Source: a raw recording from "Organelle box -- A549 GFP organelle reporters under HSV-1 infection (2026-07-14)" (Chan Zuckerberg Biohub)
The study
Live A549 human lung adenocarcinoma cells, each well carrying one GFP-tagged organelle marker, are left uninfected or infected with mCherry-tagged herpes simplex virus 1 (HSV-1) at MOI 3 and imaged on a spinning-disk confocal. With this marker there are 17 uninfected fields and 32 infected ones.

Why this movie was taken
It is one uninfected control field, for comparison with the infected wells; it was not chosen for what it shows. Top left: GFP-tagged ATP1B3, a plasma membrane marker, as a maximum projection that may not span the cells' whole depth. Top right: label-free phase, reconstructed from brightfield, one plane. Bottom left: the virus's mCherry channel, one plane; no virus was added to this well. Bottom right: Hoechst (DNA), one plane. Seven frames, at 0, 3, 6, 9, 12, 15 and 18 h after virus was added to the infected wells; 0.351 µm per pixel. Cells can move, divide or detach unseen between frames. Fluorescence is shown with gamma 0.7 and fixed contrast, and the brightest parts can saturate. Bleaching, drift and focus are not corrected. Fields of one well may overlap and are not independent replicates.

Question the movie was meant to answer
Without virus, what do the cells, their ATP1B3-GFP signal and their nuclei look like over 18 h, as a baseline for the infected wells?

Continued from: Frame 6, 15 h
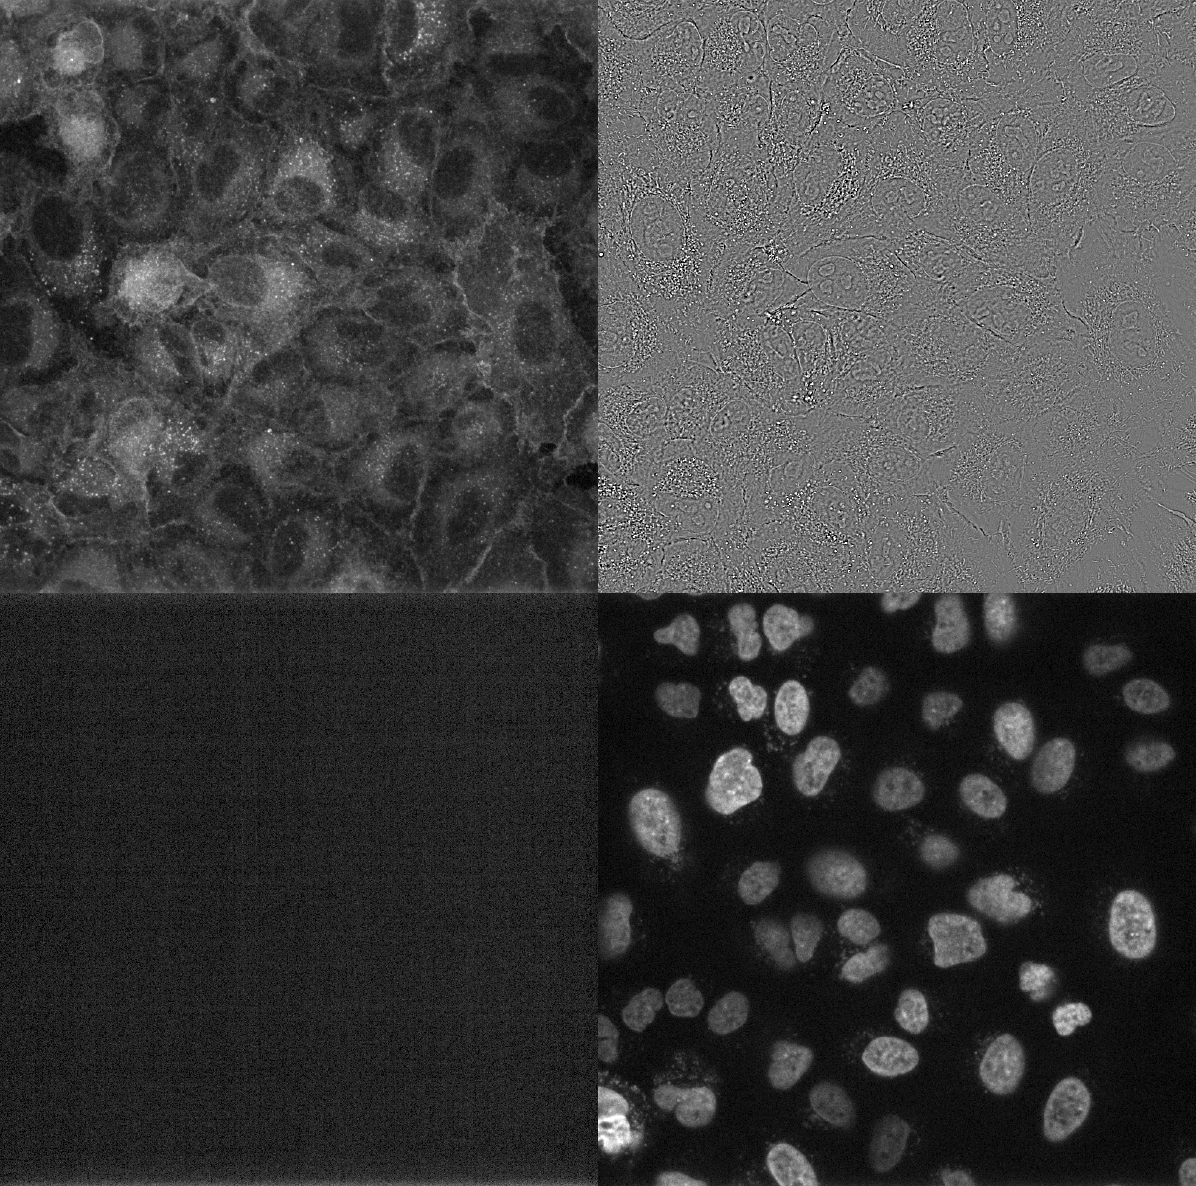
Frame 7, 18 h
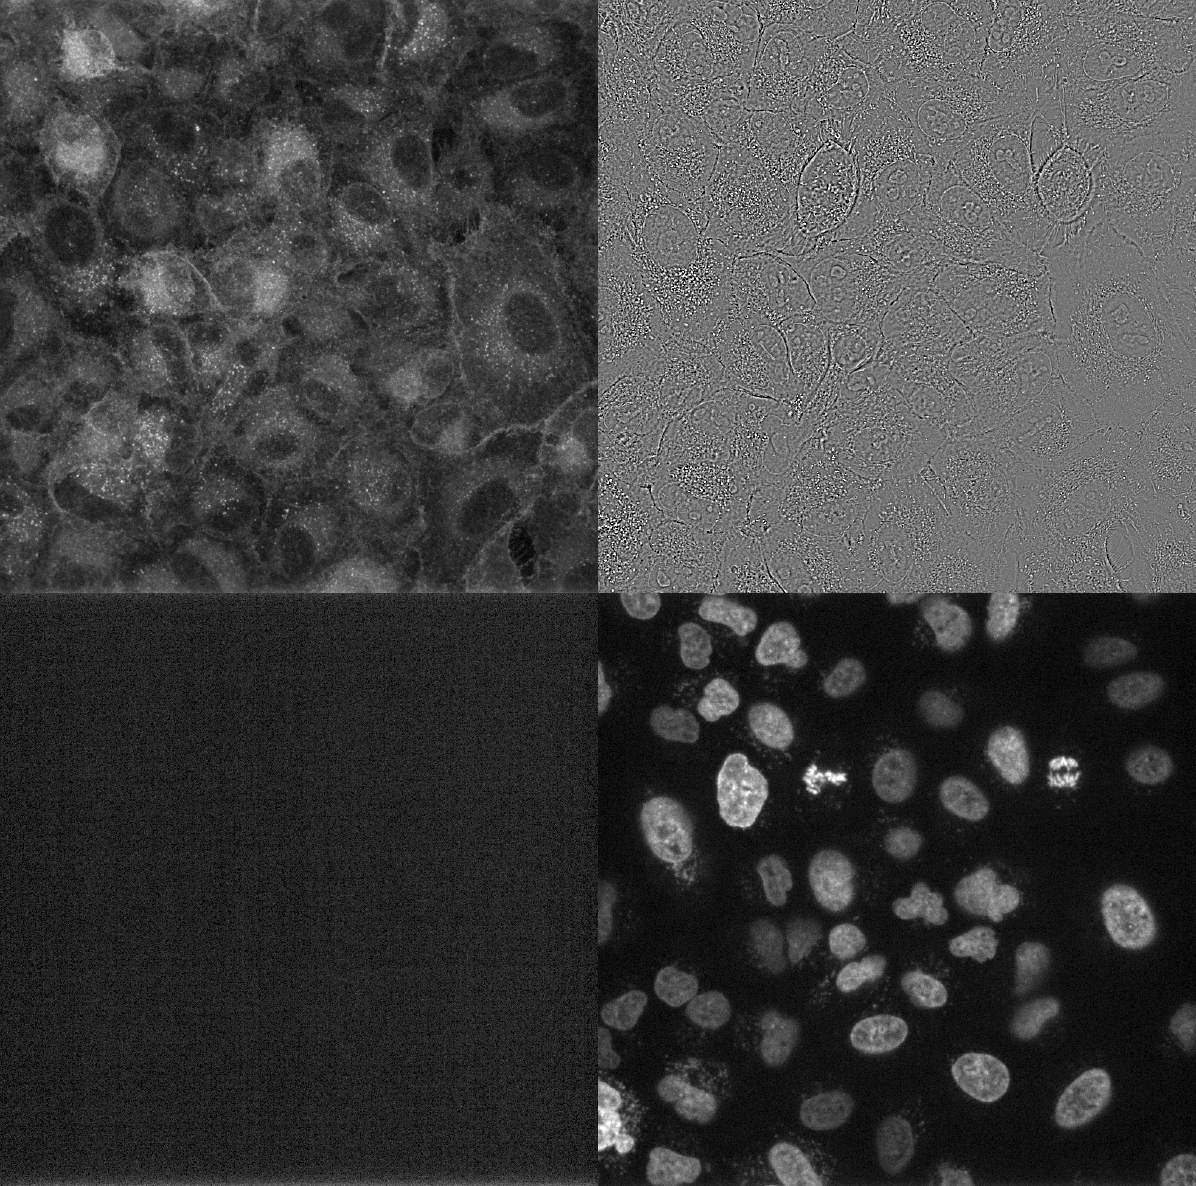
The sheet is still proliferating at 18 h, with two cells in mitosis at once. In the upper centre, condensed chromosomes are only partly gathered, fitting prometaphase. Further right, two parallel chromatin bands joined along their sides best fit early anaphase; the links could be trailing arms or bridges, although a tilted prometaphase ring is possible. Each figure lies where an oval interphase nucleus sat at 15 h. Both cells have rounded with fine, probably retraction, fibres. Their ATP1B3 rose only about 20% over the same places at 15 h and stays close to the sheet's typical level, again arguing against height as the main cause of brightness.

The angular nucleus right of centre has given way to two strongly lobed ones that together hold about its earlier area and Hoechst signal, probably daughters. The small, bright nuclei seen in the lower right at 15 h are now smoother and dimmer, which fits decondensation after division, but they are also blurred, so a focus change contributes.

The lower right margin has closed again, though a small fibre-crossed gap opened nearby. mCherry stays at background. The uninfected baseline thus includes spreading, junction remodelling, transient rounding and irregular nuclei, while ATP1B3 keeps marking borders and puncta.

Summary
These A549 cells form a migrating, dividing epithelium. ATP1B3, the Na,K-ATPase β subunit, marks their surface and the membrane traffic supplying or recycling it. At 0 h the cells sat in separate islands covering about 65% of the field, with ATP1B3 strong at contacts, free-edge spikes and puncta. By 3-6 h spreading and migration had joined most islands, although one contact broke and re-formed. Cover reached about 95% at 9 h and over 99% at 12 h; small gaps still opened and closed later, so adhesion stayed dynamic.

Division overlapped with this closure. Mitotic figures appeared at 9 h (prometaphase), 12 h (late anaphase or telophase with a chromatin bridge) and 18 h (a prometaphase and a probable early anaphase). Large nuclei replaced by small pairs suggest unseen divisions from 3-6 h onward, with about five between 12 and 15 h. Nuclei in view rose from about 30 to 55-60, probably through proliferation, with migration and focus contributing. After confluence, division and crowding made cells and nuclei smaller. Typical ATP1B3 signal fell by about a quarter up to 9 h, then levelled off; differences between cells showed no clear trend.

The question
The movie answers it clearly in outline, but only partly in quantity. Uninfected cells build a nearly continuous sheet (0 to 12 h), keep dividing (9, 12, 18 h) and remain largely attached, while mCherry stays at background in every frame. ATP1B3 keeps marking borders and puncta, with perinuclear haze and strong cell-to-cell variation (0, 15, 18 h) that mitotic cells and their daughters suggest is mostly expression level. Most nuclei stay oval and textured, but lobed, paired and very bright ones occur throughout. Rounding or irregular nuclei alone therefore cannot indicate infection. ATP1B3 drifts over time, so infected wells need time-matched controls. The plateau fits steady bleaching poorly, but bleaching, spreading and focus are not separated, and one field cannot show well-to-well variation.

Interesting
1. ATP1B3 puncta dim mainly between 0 and 3 h, level off by 6 h and stay there while the sheet keeps closing. Three other uninfected fields and one infected field also dim early, including a field already 95% covered at 0 h, so gap closure is unlikely to be the main cause. Recovery from handling, cell thinning or focus settling are possible; low confidence. Surface labelling with endosome and lysosome markers, at fixed densities and after a longer rest, would test it.

2. Segregation may be imperfect. The 12 h bridge is fairly clear, but its link to the many lobed nuclei is a guess. One large, knobbly nucleus apparently persists for 18 h without dividing, with roughly three times the typical interphase Hoechst signal at 0-12 h; in one plane this suggests, without proving, polyploidy. Hoechst with illumination could itself damage DNA; a related dye, SiR-Hoechst, causes light-dependent anaphase bridges in other human cells (PMC10509460). Minute-scale imaging with H2B and lamin reporters, with and without Hoechst, plus DNA content, would separate these.

3. Cytoplasmic Hoechst puncta increase throughout, also per nucleus, and in the other uninfected fields too. At 12-18 h about a quarter coincide with ATP1B3 puncta, twice what chance predicts, so some probably mark endosomes or lysosomes containing dye, autofluorescent material or debris; mitochondrial DNA may account for others. It matters because similar puncta in infected wells could be mistaken for viral DNA. LysoTracker, a mitochondrial marker, an unstained control and DNase-treated fixed samples would help.

